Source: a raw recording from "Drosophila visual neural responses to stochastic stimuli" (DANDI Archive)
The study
The authors image neurons of the motion-detection circuit in the optic lobe of living Drosophila by two-photon microscopy while the flies view visual stimuli. They alter ion channel expression in single cell types to ask how the timing of excitatory and inhibitory inputs sets the speed tuning of motion detection. Direction-selective T4 cells (light edges) receive excitation from Mi1 and Tm3 and inhibition from Mi4 and CT1.

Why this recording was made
It is one of many from Mi1 neurons, in control flies and flies with different channel manipulations. This female overexpresses the potassium channel slowpoke in Mi1. GCaMP6f in Mi1 brightens as calcium rises (excitation 930 nm). One fluorescence panel; scale not recorded. The clip is an excerpt (raw frames 9775-10554 of 11576), 4 raw frames averaged per movie frame: 195 frames, about 0.31 s apart, 0 to 59.69 s at the stated 13 Hz (a series header says 3 Hz, taken to be an error). Stimulus type and times in this clip are not stored. Stripes or uniform flicker are probably stray stimulus light. Frames appear already motion-corrected, which can leave black margins and jumps; bleaching is uncorrected. Contrast is fixed, with 1 px smoothing; the picture may be rotated or mirrored. The clip was not chosen for its content and may be uneventful.

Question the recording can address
Does fluorescence in the Mi1 neurons change over the minute, where and when, and can any change be told apart from movement of the tissue or stray light?

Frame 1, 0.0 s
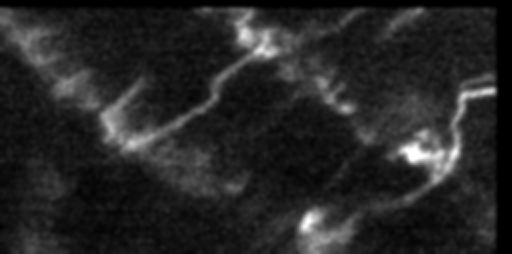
Mi1 neurons are columnar cells of the medulla that carry the "light on" signal toward motion detection. From other work, each sends one neurite down its column and branches in layers M1, M5 and M9/10. L1 hyperpolarises to light and releases less inhibitory glutamate, so Mi1 depolarises, calcium enters, and acetylcholine is released onto T4 dendrites in M10. Mi1 kinetics therefore help set when excitation reaches T4 relative to inhibition from Mi4 and CT1. Slowpoke, a potassium channel opened by calcium and depolarisation, should hasten repolarisation when overexpressed, perhaps making Mi1 responses briefer; GCaMP6f would report this only with some smoothing.

Here two roughly parallel bands of Mi1 branches are joined by thin neurites, as expected for layered arbors along column axes. The bands are probably two of the three arbor layers, but which ones cannot be told. One neurite links both bands, while another passes a compact arbor and bends away, leaving the field. That arbor and a terminal-like swelling farther along its neurite are brightest, and other branches are faint. This could reflect higher resting calcium, more indicator, or better focus; one frame cannot separate these, so it serves as a baseline rather than evidence of a response.

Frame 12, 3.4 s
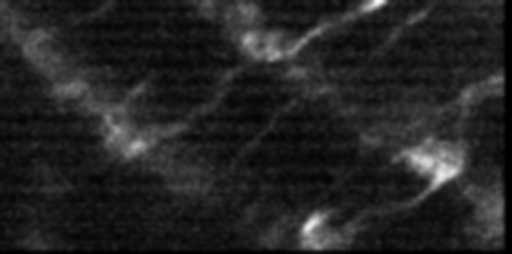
One Mi1 cell probably fires a brief calcium transient soon after the start, and the medulla tissue then moves in depth, carrying different parts of the same neurons through the imaging plane. From 0.3 to 1.5 s, a varicosity in the upper band, the thin neurite below it, that neurite's terminal branches and the process leaving the field brighten two- to threefold at 0.9 s and then decline. The neurite linking the two bands barely changes over that rise, so this shared path suggests calcium in one cell rather than new focus. Fine stripes from 0.6 s or slightly earlier suggest stray stimulus light, so visual drive is possible.

From about 2.2 s, the linking neurite fades just as its apparent continuation beyond the upper band emerges and brightens, and a different thin neurite appears between the bands. The compact arbor loses its ring-like branch and becomes broader and more diffuse. Calcium could dim or brighten a branch, but would not exchange which segments are visible. Brain movement from muscle or gut contractions is a plausible cause, and it masks any later response.

The process leaving the field, earlier described as one neurite, resolves into two side by side.

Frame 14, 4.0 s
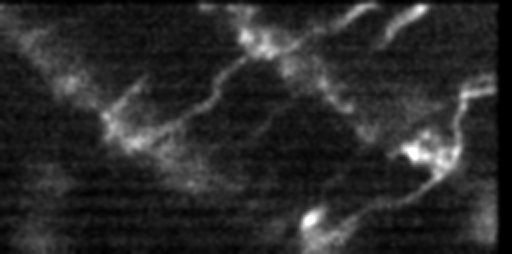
The medulla tissue appears to have moved back in depth, returning the Mi1 neurons most of the way to their starting plane and supporting movement over calcium as the cause of the earlier change. Little shifts by 3.7 s, apart from a short upper stretch of the neurite beside the compact arbor coming into view. By 4.0 s that neurite is continuous around the arbor, whose ring-like branches are resolved again, and the neurite linking the two bands is sharp along its length. Meanwhile, the linking neurite's continuation beyond the upper band fades. The thin neurite that had appeared between the bands is still as clear as before, so the return is not yet complete.

Such a quick, opposite exchange across several cells fits brain tissue relaxing after a brief push, perhaps a muscle contraction. The arbor's brightest spot is brighter than at 3.4 s, but sharper focus would do the same, so a superimposed Mi1 calcium rise is neither shown nor excluded. Comparing this frame with the baseline is fairer than comparing it with the displaced frames, though the two planes do not match exactly.

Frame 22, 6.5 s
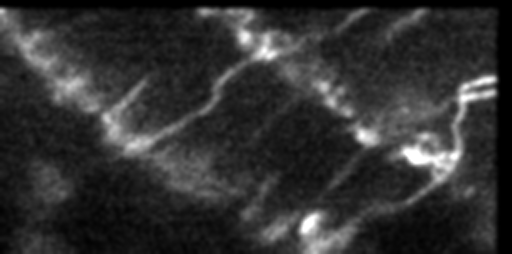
Several Mi1 neurons probably raise their calcium here, the best candidate so far for a shared response. Many branches of the lower band dim slightly until about 5.2 s, then brighten from 5.5 s to a high level at 6.2 s without changing outline. The outer arbors more than double. Beads along the upper band follow, and a varicosity near the compact arbor, the thin neurite below it and the paired neurites leaving the field are brightest at 6.5 s. The stripes fade out at about 5.2 s, just before the rise, and the gaps between arbors then flicker, up to about 40% brighter at 5.8 and 6.5 s than at 4.9 s. The arbors gain far more than the gaps do, and the lower band is high at 6.2 s when the gaps are not, so stray light alone is unlikely.

The neurite linking the bands keeps its course and changes little, arguing against a large repeat of the earlier displacement. A small depth shift may still contribute: a segment beyond the upper band has faded since 4.0 s, and faint branches emerge beside the terminal-like swelling.

The varicosity and thin neurite are probably those that brightened briefly before 1.8 s, which would fit repeated activation. Columns could respond unequally because each Mi1 samples a different point in visual space. A change from steady to flickering light could drive the rise, but this rests on one coincidence.

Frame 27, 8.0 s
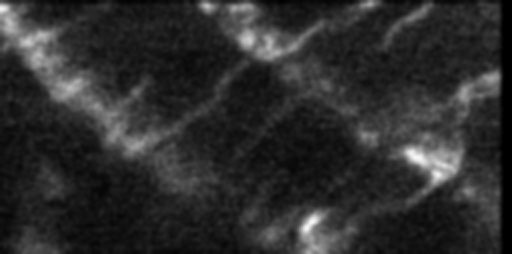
The medulla tissue has probably been pushed in depth again, in the same direction as in the earlier displacement. The Mi1 neurons hold their shape until 7.7 s. Then, within about 0.3 s, the neurite linking the bands fades, its continuation beyond the upper band strengthens, a thin neurite between the bands becomes clearer, and the compact arbor loses its ring-like branch. The same exchange of segments was seen at 3.4 s, so the tissue probably returns to a similar displaced position. Recurring muscle or gut contractions could do this, but two episodes do not establish a rhythm.

Before the push, the varicosity near the compact arbor dims unevenly and the paired neurites weaken slightly without changing outline, which could be calcium falling after the possible response at 6.5 s. The upper-band beads peak later, around 7.1 s, so this is not one shared decay. The sharp dimming at 8.0 s says nothing about slowpoke-driven repolarisation, because these branches are leaving focus.

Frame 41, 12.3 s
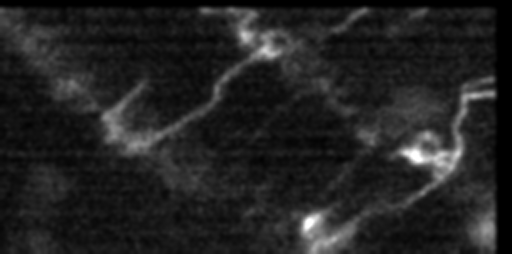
The medulla tissue has probably relaxed from its second push, and Mi1 calcium then probably falls in the outer lower band as the stripes return. The displaced arrangement lasts through 9.5 s, about as long as the first episode, which fits a recurring body or gut contraction. By 10.2 s the neurite linking the bands sharpens, the compact arbor regains its ring-like branch and the paired neurites separate.

Stripes return at about 10.5 s. Between 10.2 and 11.1 s the outer stretch of the lower band falls to about 40% of its brightness, while the linking neurite is nearly unchanged and the adjoining arbor and its side branch stay sharp. This stretch had stayed bright since about 6 s in the relaxed and displaced planes alike, so falling calcium explains the change better than lost focus, although a brief shift at 10.8 s adds some blur. The upper-band beads lose about 60% and the paired neurites about 40% more gradually by 12.3 s, which a calcium decline would also produce.

The gaps between arbors flicker from frame to frame before the stripes return and are steady afterwards, at much the same average level. The Mi1 cells may therefore have lost a flickering drive rather than light itself, but the stimulus is not known.

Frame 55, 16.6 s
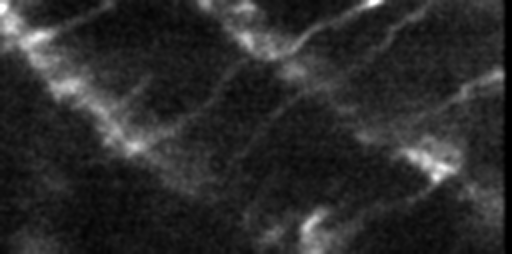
The medulla tissue has probably been displaced in depth a third time, after which Mi1 calcium may have risen in the lower band. The Mi1 neurons keep their arrangement through 14.5 s, with only small fluctuations in focus and brightness. By 15.1 s the linking neurite and the ring-like branch are lost, while the linking neurite's continuation beyond the upper band strengthens. This repeats the earlier exchange, so the general dimming at 15.1 s is not evidence of repolarisation.

The lower-band arbors then regain structure by 16.0 s, including a side neurite at their outer end, and brighten along much of their length by 16.6 s with little change in outline. Dark gaps between arbors argue against added stray light, and calcium entry into several Mi1 cells is plausible. However, a thin neurite beyond the upper band dims over the same step, so continuing depth drift may contribute. Stripes plain until about 15.1 s are weak by 16.0 s, perhaps marking a stimulus change, but its timing coincides with the movement.

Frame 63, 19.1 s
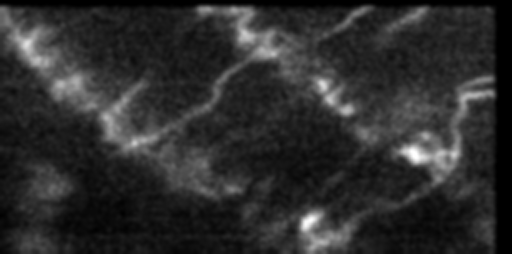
The medulla tissue has probably relaxed from its third push, returning the Mi1 neurons close to their earlier plane, while calcium in the outer lower band probably stays high. Those arbors dim by about a third at 16.9 s, when the stray light also dips, and recover by 17.2 s. They then remain more than twice as bright as at 15.1 s through 19.1 s, in the displaced and the relaxed plane alike. That persistence supports reading the rise at 16.6 s as calcium rather than focus.

At 17.5 s both arrangements overlap: a thin neurite runs from the paired neurites toward the upper band while another bends past the compact arbor. By 17.8 s the first has nearly gone, the bending neurite and linking neurite are sharp, and the ring-like branch is back. The pair therefore probably includes neurites taking different paths at different depths.

Upper-band beads then emerge from haze by 18.2 s and strengthen, while a side branch of the lower band stays sharp. Slow settling explains this, though added calcium in the beads is possible. The pushes began roughly five and a half to seven seconds apart, hinting at a rhythmic contraction.

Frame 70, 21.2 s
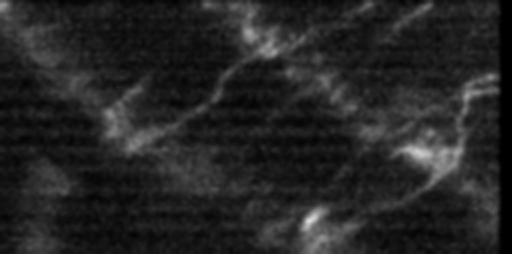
The medulla tissue is probably starting a fourth push in depth, after calcium has fallen in the outer lower band and another set of Mi1 branches has brightened briefly. The outer lower-band arbors are sharpest at 19.4 s, lose about a third of their brightness by 19.7 s as the stray light halves, and keep dimming to a faint haze by 21.2 s. The neighbouring arbor and linking neurite keep their outlines until then. Because the outer arbors were bright in both planes between 16.6 and 19.1 s, falling calcium is likely, with some loss of focus toward the end.

Against that decline, the upper-band beads dim by 20.0 s and roughly double at 20.6 to 20.9 s, along with a neurite beyond that band and the diffuse inner stretch of the lower band. Stripes return over the same period while the outer arbors go on dimming, so these branches may belong to other cells that respond at a different phase. A depth change could also contribute.

By 21.2 s the beads fade just as the linking neurite's continuation strengthens and a thin neurite reappears from the paired neurites toward the upper band. That partial exchange, about six seconds after the third push, strengthens the case for rhythmic contraction and makes the dimming of the beads unusable as calcium decay.

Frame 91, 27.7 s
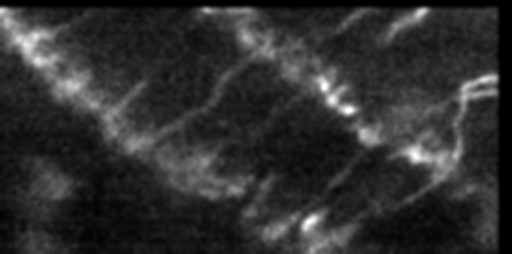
The Mi1 neurons probably raise their calcium from 25.5 s, as the stripes disappear, and again by 27.7 s, after the medulla completes and relaxes from its fourth push in depth. At 22.2 s the linking neurite nearly disappears while its continuation strengthens. The linking neurite is back by 23.4 s, but the neurite bending around the compact arbor returns only by 24.6 s, so recovery is gradual.

The tissue then holds its relaxed plane. The varicosity near the compact arbor and the thin neurite below it double at 24.9 s, still under stripes, and the outer lower-band arbors brighten by about two-thirds at 25.5 s while the linking neurite stays constant. Calcium entry explains this better than returning focus. Between 26.5 and 27.7 s, both bands, the upper-band beads, the paired neurites and the thin neurite below the varicosity brighten together, again with little change in the linking neurite. The stray light nearly doubles over that step, but the bands and beads gain several times more than the gaps do, so added light alone cannot explain it. Brightening along with the light would suit an ON cell.

The pattern resembles 6.5 s, strengthening the case for shared Mi1 activation. Both rises followed loss of the stripes. A movement-linked cause is less likely because the plane held, but it is not excluded.

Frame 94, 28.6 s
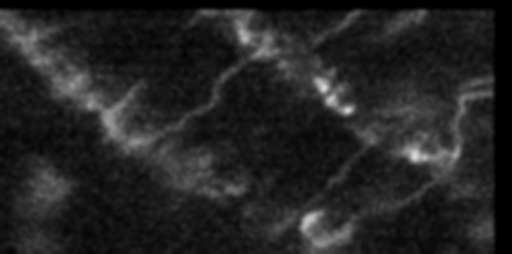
Mi1 calcium probably falls after the rise at 27.7 s, perhaps following a dip in stimulus light, while a depth shift of the medulla changes which parts of the arbors are in focus. The outer lower-band arbors lose about 40% of their brightness by 28.3 s with their outline largely kept. The gaps between arbors dim by a similar fraction over the same two frames, but the arbors lose about four times more signal, so the lost stray light is only a small part of it. The paired neurites fall steadily through 28.6 s, and the upper-band beads fade only modestly, so this is not one synchronous decay.

Meanwhile, the linking neurite and the base of the lower-band side branch sharpen, the lowest upper-band bead fades, and the terminal-like swelling opens from a compact spot into a hook. Such changes of shape within a second point to a new depth, so the dimming cannot measure slowpoke's effect on repolarisation.

A fifth push would be due about now if the rhythm were regular. However, the linking neurite and its continuation stay visible together, so this is either a different or smaller shift, or only an early stage.

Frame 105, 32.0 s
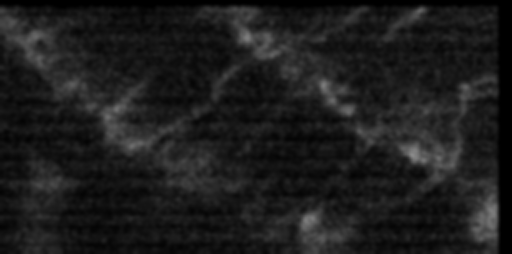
The medulla tissue probably undergoes its fifth push in depth, and while it is displaced one Mi1 cell brightens briefly as calcium falls in the outer lower band. First the outer lower-band arbors brighten strongly at 29.2 s, when stray light is also brighter, but the hook-like swelling closes, so focus and calcium are mixed. From 29.5 to 29.8 s the linking neurite nearly disappears and a straight neurite joins the paired neurites to the upper band, the familiar displaced arrangement. It comes about eight seconds after the fourth push, so the rhythm is loose.

Stripes return at 30.5 s. Between 30.2 and 30.8 s the outer lower band loses about 40% while that arrangement holds, as falling calcium would allow. At 30.5 s the varicosity, its terminal branches, the straight neurite and the paired neurites brighten by half to double, fading over the next half second to one second. Opposite changes in one held plane argue against depth alone. The brightening branches are probably the same cell that was active near 0.9 s, when stripes had also just appeared.

By 32.0 s the linking neurite and the neurite beside the compact arbor have returned, yet both bands and the beads remain dimmer than at 28.6 s. Lower Mi1 calcium would fit, but the hook is not restored and the linking neurite is also dimmer, so the plane is not fully matched.

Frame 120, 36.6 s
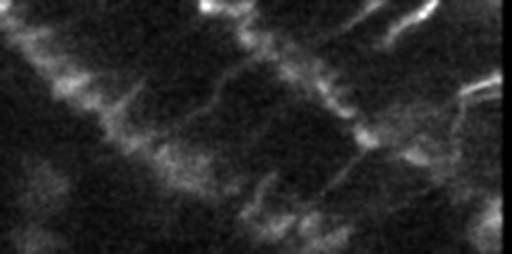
Mi1 calcium probably rises between 35.4 and 36.6 s, the strongest case for a response so far. While stripes persist, the arbors stay dim apart from a small brightening of the varicosity and paired neurites at 33.8 to 34.2 s, and fall to their faintest at 35.1 to 35.4 s, although blurring then makes depth partly responsible. Once stripes vanish by 35.7 s, the outer lower band doubles within 0.3 s and keeps rising, together with the upper-band beads, the paired neurites and the neurite farther beyond the upper band. Most of this precedes any new displacement, which begins only at about 36.3 s. The linking neurite and compact arbor brighten far less, so neither a uniform gain in light nor a simple return to focus explains it.

Brightening near 6, 16, 26 and 36 s suggests a roughly ten-second cycle, unlike the looser pushes; this weakens the earlier movement-linked explanation. A repeating stimulus could drive it. The average stray light changes little when the stripes vanish, but it becomes less steady from frame to frame, so the Mi1 cells may be responding to a change in flicker rather than to a brighter screen. This cannot be used to judge slowpoke.

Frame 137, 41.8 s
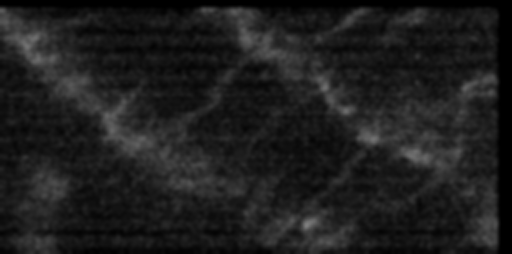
Mi1 calcium probably stays high through a sixth push of the medulla, then falls across both bands after 40.0 s, the clearest decline so far. By 37.5 s the linking neurite fades and the straight neurite reappears; after a partial return at 38.5 s and a second excursion at 39.4 s, the tissue relaxes by 40.0 s. In that plane, close to that at 36.6 s, the outer lower band is brighter than before, so calcium there may have kept rising.

By 40.9 s both bands and the paired neurites dim strongly while the linking neurite, the ring-like branch and many outlines persist, which neither lost focus nor a uniform loss of light readily explains. They dim further by 41.8 s, when some blurring may contribute.

Stripes return with the decline, about five seconds after vanishing, supporting a roughly ten-second stimulus cycle and weakening the earlier link between returning stripes and brightening at 20.6 s. Its light polarity remains unknown, and slowpoke's contribution cannot be judged without controls.

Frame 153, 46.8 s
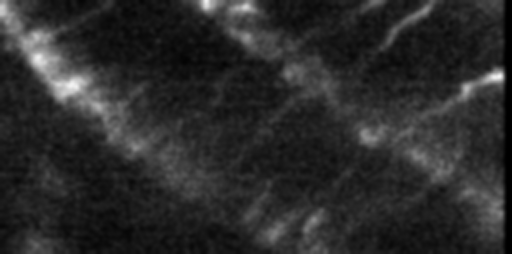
Mi1 calcium probably rises again by 46.8 s, on the ten-second schedule suggested earlier, and the rise begins before a seventh push of the medulla overlaps it. While stripes persist the outer lower band stays dim, but other branches brighten briefly. At 42.2 s the varicosity near the compact arbor, the thin neurite below it, its terminal branches and the paired neurites brighten two- to threefold, fading over the next second. The linking neurite does not change, so this is probably a calcium transient in one cell, the same one that brightened at 30.5 s. At 42.8 s the upper-band beads, the inner lower band and a neurite beyond the upper band brighten instead, fading by 43.4 s; finer structure appeared with them, so focus and a second short transient cannot be separated.

Stripes weaken by 45.2 s and are gone by 45.8 s. The outer lower band more than doubles between 44.9 and 45.5 s, before the linking neurite fades again at 45.8 s, and then brightens further with its broad outline kept. At 46.2 s stray light halves while these arbors stay bright. By 46.8 s the straight neurite joins the paired neurites to the upper band and the bead chain is lost in haze, marking the displaced plane. Similar displacement at 30.8 s accompanied dim arbors, so depth alone is an incomplete explanation. The fifth such recurrence strengthens the case for periodic visual drive, though the uneven amplitude remains uninterpretable.

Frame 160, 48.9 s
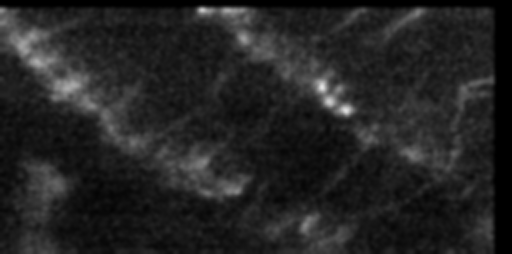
The medulla tissue relaxes from its seventh push in depth, while the Mi1 calcium rise in the outer lower band lasts until about 48.6 s before becoming hard to judge. In the displaced plane, the arbors dim slightly at 47.1 s and recover at 47.4 s as stray light dips and recovers, so this small change need not be movement. By 48.0 s the bead chain returns and the paired neurites separate, with the outer lower band still bright. The straight and bending neurites overlap until 48.3 s; by 48.6 s only the bending one is clear and the linking neurite is sharp, and the outer lower band has lost little. Its brightness therefore outlasts the change of plane, as raised calcium would.

The outer lower band and the neurites beyond the upper band then dim by 48.9 s, but the beads stay bright and the inner lower band resolves into curved branches as the linking neurite fades again. Continuing depth drift explains these opposite changes better than a shared calcium decline. No clear return of stripes accompanies the dimming, so it neither marks a stimulus change nor measures repolarisation.

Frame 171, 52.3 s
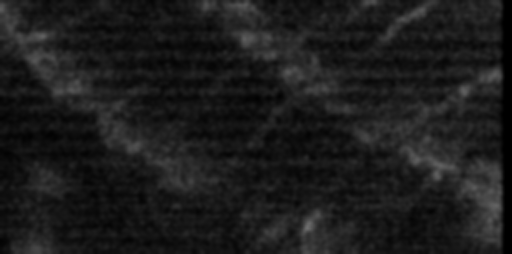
One Mi1 cell probably fires a brief calcium transient at 50.5 s while calcium in the outer lower band begins to fall, before an eighth push of the medulla hides both. From 49.5 to 50.2 s the linking neurite keeps its course and the outer lower band is still nearly twice as bright as under the last stripes, so its rise lasts most of the stripe-free period.

As stripes return at 50.5 s, the varicosity, the thin neurite below it and its terminal branches beside the hook brighten together by half to double along an unchanged path, with the upper of the paired neurites; all largely fade by 51.7 s. That continuity suggests one cell, probably the one that brightened near 0.9, 30.5 and 42.2 s, also with stripes present. Its side branch sharpens too, so focus may contribute.

The outer lower band meanwhile falls by about 40% by 50.8 s, repeating 40.9 s and supporting the ten-second cycle. The upper-band beads and inner lower band instead brighten to a peak near 51.4 s with the tissue still in its relaxed plane. Cells viewing different points could respond at different phases. By 52.3 s the straight neurite and general dimming mark displacement, not repolarisation.

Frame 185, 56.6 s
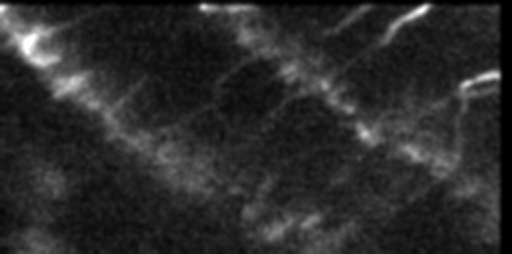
Mi1 calcium probably rises sharply by 56.6 s, the sixth brightening near the ten-second schedule and among the clearest, after the medulla relaxes from its eighth push. The lower band brightens briefly at 52.9 s, but blurs and dims by 53.8 s in the displaced plane, so that change cannot be assigned to calcium. At 54.8 s the bead chain doubles and the inner lower band brightens with the lower-band side branch as the tissue returns, while the outer lower band stays dim; returning focus may explain this, though the beads fade again by 55.4 s.

Stripes weaken at 55.4 s and are gone by 55.7 to 56.0 s. Between 56.0 and 56.6 s the outer lower-band arbors double in nearly the same outline. The paired neurites and those beyond the upper band are also brighter than they were under the stripes. The side branch changes little. Most of the outer-band rise comes by 56.3 s, before the gaps between arbors brighten, so stray light is unlikely to cause it.

The straight and bending neurites are visible together, so the plane is still settling and focus may enlarge the rise. The unequal brightening could reflect columns viewing different points. Periodic visual drive is better supported, but slowpoke's effect remains untested.

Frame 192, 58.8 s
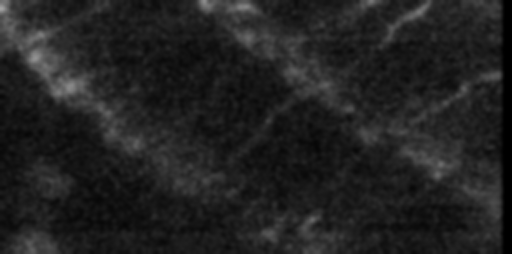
The medulla tissue is probably pushed in depth a ninth time, about six seconds after the eighth, cutting short any view of how long the Mi1 calcium rise lasts. The outer lower-band arbors lose about 40% by 57.2 s while their side branch and the linking neurite stay clear, then largely recover at 57.5 s, when the upper-band beads are at their brightest. The stray light dips and recovers in step, by far less than the arbors do, as an ON cell following a brief dimming of the screen would produce. Calcium therefore probably stays raised until 57.8 s, following the light within that period rather than holding one level.

By 58.2 s the beads and arbors soften. By 58.5 s the linking neurite, the neurite bending past the compact arbor and the lower-band side branch are lost, while the straight neurite and another between the bands emerge: the familiar displaced arrangement, still held at 58.8 s. The general dimming comes about three seconds after the stripes vanished, earlier than the decline near 41 s, so it fits lost focus better than repolarisation, though some calcium fall could be hidden within it.

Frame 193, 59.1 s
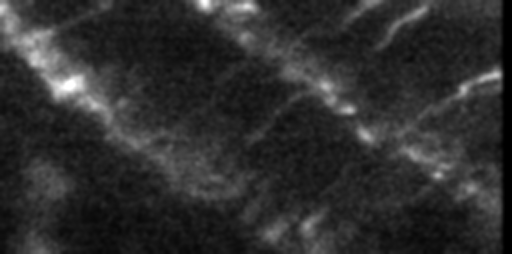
Mi1 calcium probably rises while the medulla tissue is still displaced by its ninth push. Within 0.3 s the outer lower band doubles in brightness, and one arbor there becomes the brightest structure in view. The upper-band beads reappear as separate spots, and the paired neurites and neurites beyond the upper band brighten. The displaced arrangement holds: the thin neurite between the bands is clearer than before, the straight neurite remains, and neither the linking neurite nor the neurite bending past the compact arbor has returned. Relaxation is therefore not the main cause, although the sharper detail suggests that the tissue is steadier within its new plane.

The gaps between arbors also brighten by about a quarter, which is far too little to account for the arbors as added light. A brighter screen followed by calcium entry would suit an ON cell, and GCaMP6f can brighten this fast, but one step cannot prove it.

Mi1 calcium probably stays able to rise about three seconds after the stripes vanished, as in the cycle near 36 to 40 s. The dimming at 58.5 to 58.8 s may therefore include a brief calcium dip as well as lost focus.

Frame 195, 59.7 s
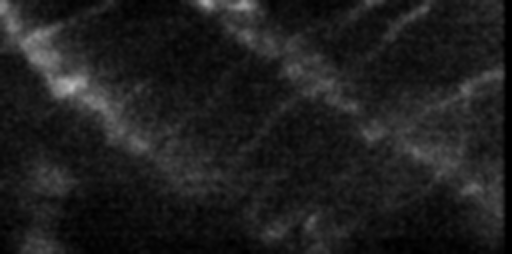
Mi1 calcium probably falls in the outer lower band while the medulla tissue stays displaced. By 59.4 s the brightest arbor there dims and loses definition while the side branch just beyond it sharpens, and the upper-band beads blur into haze. Opposite changes in adjoining branches suggest that some depth shift continues within the displaced arrangement, since the straight neurite persists and the linking neurite does not return.

By 59.7 s that arbor regains much of its 59.1 s outline but stays far dimmer. The side branch, the paired neurites leaving the field and the thin neurite between the bands also fade along largely unchanged paths. The stray light falls by about a third between 59.1 and 59.7 s, much less than the arbors lose, so falling calcium as the screen dims is plausible within GCaMP6f's speed. A decline is also due about now on the ten-second cycle, but stripes have not clearly returned and the blur persists.

Over the minute, periodic Mi1 activation is the best-supported calcium signal: the outer lower band brightens each time the stripes vanish and dims each time they return. Repeated movement and unknown stimulus times still prevent reliable decay timing and any test of slowpoke's effect.

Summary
Mi1 neurons carry "light on" signals down medulla columns. In other work, light relieves inhibition from L1, so Mi1 depolarises and calcium enters (PMC6079023); Mi1 then excites T4. Here two Mi1 arbor layers, joined by thin neurites, changed through two overlapping processes.

First, the medulla was probably pushed in depth about nine times (near 2, 8, 15, 21, 30, 37, 46, 52 and 58 s). Each push exchanged the linking neurite for other segments and shifted the frame sideways, and the tissue then relaxed over about one to a few seconds. Muscle or gut contraction is a plausible cause.

Second, Mi1 calcium probably followed a ten-second cycle. The outer lower band rose 1.7- to 2.7-fold each of the six times stripes vanished (near 5, 15, 25, 35, 45 and 55 s), and fell to 40–55% each of the five times they returned. The average stray light barely changed at these switches, but it varied two to three times more between frames without stripes. The stimulus was therefore probably about five seconds of steady light alternating with five seconds of flicker. Recordings from a control and two other slowpoke flies show the same alternation. Slowpoke should hasten repolarisation, but its effect could not be judged.

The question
Largely answered. Mi1 fluorescence changes repeatedly, most consistently in the outer lower band, which is twice as bright without stripes as with them. That difference holds in both the relaxed (1.8-fold) and displaced (2.1-fold) tissue, and the linking neurite shows none, so movement cannot explain it. Stray light is unlikely to be the main cause, because arbors change far more than the gaps. Exchanged segments identify displacement, for example at 3.4, 8.0, 15.1, 29.8 and 58.5 s. During flicker, arbors tend to be brighter in frames with more light and in the next frame, in all four recordings, as ON cells should be; the correlation is modest. Absolute amplitude, decay time and slowpoke's effect cannot be determined without stimulus times, a calcium-independent label and matched control flies.

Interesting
1. The medulla moves about every five and a half to nine and a half seconds, off the ten-second calcium cycle. This could reflect gut or muscle contraction. Movement: high confidence; cause: low. Co-express tdTomato, image volumes, and film the proboscis and abdomen.

2. The varicosity, its thin neurite, terminal branches and one of the paired neurites, probably one cell, brightened together for about a second at 0.9, 30.5, 42.2 and 50.5 s, all with stripes present and the outer lower band dim or falling. The upper-band beads and inner lower band did so separately, for example at 20.9 and 51.4 s. Different columns may view different points and respond at different phases. Moderate confidence; focus contributes to some events. Map receptive fields cell by cell, with timed flashes.

3. Between the stripe periods at 11–15 s and 41–45 s, the linking neurite and compact arbor fell to about 40%, whereas the outer lower band and beads rose slightly. Uniform bleaching cannot explain this. Slow depth drift is likeliest; falling resting calcium in those cells is possible. High confidence in the change, low in a calcium cause. Compare ratiometric volumes at both times.

